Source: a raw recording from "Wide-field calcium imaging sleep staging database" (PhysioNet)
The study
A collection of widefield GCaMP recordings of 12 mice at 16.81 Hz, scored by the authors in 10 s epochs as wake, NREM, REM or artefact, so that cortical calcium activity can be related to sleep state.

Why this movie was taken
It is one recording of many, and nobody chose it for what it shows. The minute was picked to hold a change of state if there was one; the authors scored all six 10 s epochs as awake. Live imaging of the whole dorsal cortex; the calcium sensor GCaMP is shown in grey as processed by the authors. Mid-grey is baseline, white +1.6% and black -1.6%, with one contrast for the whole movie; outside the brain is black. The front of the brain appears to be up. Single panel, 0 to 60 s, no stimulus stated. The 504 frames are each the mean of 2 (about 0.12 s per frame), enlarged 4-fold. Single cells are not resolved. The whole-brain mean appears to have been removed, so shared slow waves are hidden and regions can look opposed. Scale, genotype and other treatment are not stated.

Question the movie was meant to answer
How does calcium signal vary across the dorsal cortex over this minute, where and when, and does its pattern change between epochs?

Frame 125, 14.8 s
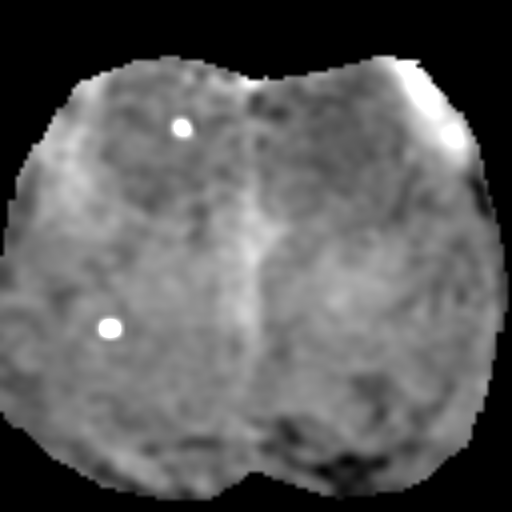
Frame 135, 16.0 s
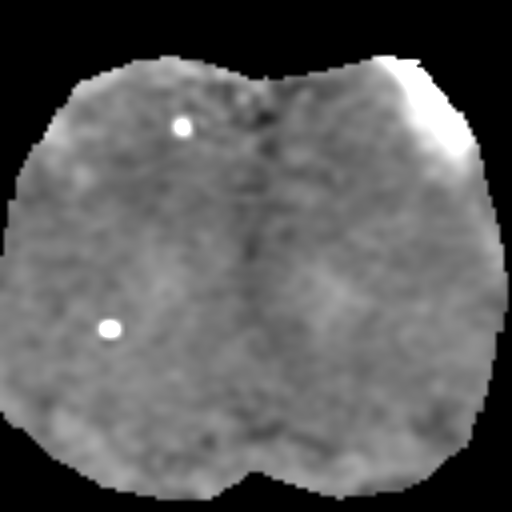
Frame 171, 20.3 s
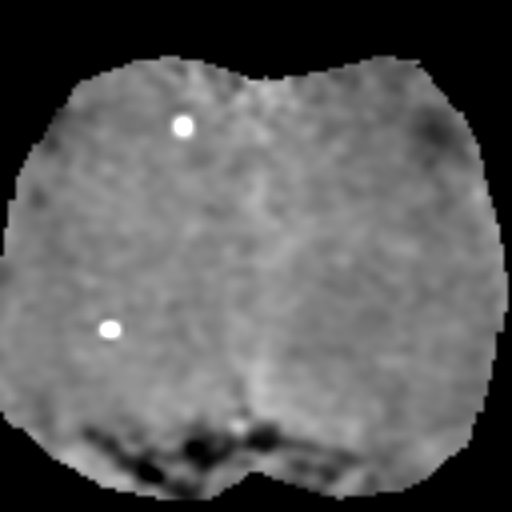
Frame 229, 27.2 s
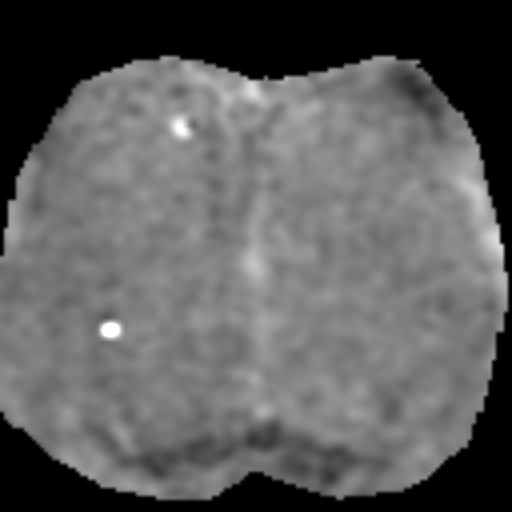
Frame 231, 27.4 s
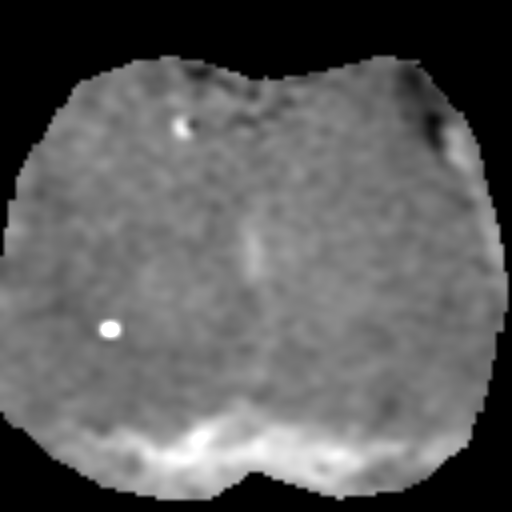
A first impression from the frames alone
Paired central patches seem to scale with movement duration, not vessel-jolt size. Seen: clear pairs form at 14.1-17 and 41-43.3 s, during the two long episodes, and fade smoothly over one to two seconds after the vessels settle. Large brief jolts at 35.9 and 48.9 s leave at most faint traces, and 27.6 s a short weak pair. Inference: this dissociation is evidence against displacement or mean removal as the main cause, and fits limb or trunk sensorimotor firing, or its sensory feedback. The persistent right bias could be asymmetric movement or uneven optics. GCaMP decay is compatible, but local blood volume also changes this slowly.

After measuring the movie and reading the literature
Paired mid-cortex patches after jolts; duration role unproven
In one awake mouse, 7 of 40 jolts of the brain image (presumed body movements) were followed by a pair of mid-cortex patches, one on each side, that brightened by about 0.1–0.3% for a few seconds; whether movement length or jolt size sets the response could not be separated.

What cannot be tested comes first: there is no limb video, reflectance channel or map of somatosensory areas, so the jolts are only presumed to be body movement, the area is judged from position, and calcium cannot be separated from blood.

What is seen is real but occasional. In the main movie, patches either side of the midline rise to 0.45% (right) and 0.27% (left) at 14.9 s and 0.42% and 0.26% at 41.2 s, then fade over two to three seconds, outlasting the vessel movement. Across four recordings of this mouse, 7 of 40 bouts gave such a pair, at least one per recording; quiet windows did so 2.2% of the time. Thirty-three bouts did not, and in four both sides fell. Control discs in lateral and posterior cortex do not rise, and front cortex falls. The left response repeats in four of four recordings, the right in three: it is absent in fc4. The pooled map is not mirror-symmetric beyond chance (p 0.073), and the right patch was somewhat raised before jolts. Ms1 had too few jolts to test.

Could processing make it? Averaging two frames and 4-fold enlargement cannot create slow patches. Uniform mean removal cannot create a patch relative to its own ring; pixelwise regression might leave structure, and clipping limits the measured jolt size. The minute was chosen for a possible state change, not for this event.

The reader's argument is weak. The jolts at 35.9 and 48.9 s are smaller (1.01 and 0.82%) than those in the patch episodes (1.79 and 1.66%); only 27.4 s is matched, and its pair is weak. Over 40 bouts, patch change follows jolt size (rho 0.43) at least as well as duration (0.36); with size fixed, duration adds nothing detectable (0.03, -0.32 to 0.42). Yet pairs followed 5 of 10 long and 2 of 10 short large jolts, and none of 20 small ones. Duration and size are too entangled to separate, so duration scaling is unproven, not disproved.

The likeliest explanation is ordinary: some movements activate limb or trunk somatosensory cortex on both sides, as widefield calcium already shows for running (PMC10986998). The slow tail, and a right undershoot negative in all four recordings (pooled z -2.9), may be blood volume or the overcorrection this laboratory has itself suggested (PMC5648115); GFP alone changes by about 1% at locomotion onset (PMC12119086). The dataset's own paper was not found.

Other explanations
1. Blood volume or correction error alone (about 25%). For: slow fade; right undershoot; slow midline darkening after both main episodes; GFP alone changes about 1% at locomotion onset (PMC12119086). Against: response already present at 0-0.6 s. Untested: no reflectance.
2. Brain displacement as main cause (about 7%). For: 0 of 20 small jolts gave a pair, and jolt size predicts patch size at least as well as duration. Against: patches persist with the jolt index at baseline, sit off the large vessels, and the 1.5-4 s map differs from the jolt-time map. A held, non-shaking displacement is not excluded.
3. Mean removal as main cause (about 3%). Uniform subtraction cannot make a patch relative to its ring, but pixelwise regression of the mean could leave spatial structure; raw data were not available.
4. Duration scaling, the reader's claim (about 25%, overlapping with the main explanation). For: 27.4 s case; 5 of 10 long versus 2 of 10 short large jolts. Against: zero partial correlation; a 3.7 s bout in fc3 (32.5 s) gave 0.00, fc4 36.3 s gave -0.12, fc4 51.1 s gave -0.14 from a raised start, while a 0.7 s bout in fc4 gave +0.24.
5. Right bias from optics or asymmetric movement: cannot tell. The right disc varies more in 4 of 4 recordings.

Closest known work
Nearest: PMC10986998 (opened in passages): widefield calcium in head-fixed mice; forelimb and hindlimb somatosensory areas on both sides contribute most to telling running from rest. Same: bilateral limb S1 and movement. Differs: treadmill with measured speed; no post-movement decay or bout-duration analysis in the passages read.
PMC8802326 (opened in passages): fidgeting and locomotion drive neural activity and blood volume, contrasting forelimb/hindlimb with frontal cortex. Differs: haemodynamics and electrodes, not GCaMP.
PMC5648115 (opened in passages): earlier paper of the same laboratory; localised hindpaw maps and slow, possibly overcorrected decay. Differs: anaesthetised, electrical stimulus.
PMC12119086 (opened in passages): haemodynamic GFP signals at locomotion. Differs: V1 and ACC, no calcium indicator in those data.
Left as new: nothing established; only a 2-3 s tail with a right-sided undershoot in one mouse, of unknown cause.

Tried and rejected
Repeated frames: none. Bout thresholds on fc1 alone: too few events, so pooled. Single-bout maps: vessel and edge residue dominates many. Four bout settings: duration partial -0.12 to 0.13, jolt-size partial 0.23 to 0.35; in two settings duration alone was not significant (rho 0.13 and 0.16). Mirror symmetry as evidence: dropped, p 0.073. Midline as blood-volume proxy: inconsistent across movies. Ms1 as a second mouse: too few jolts. My first wording, "duration scaling fails", was too strong and is withdrawn after the counts in a check.

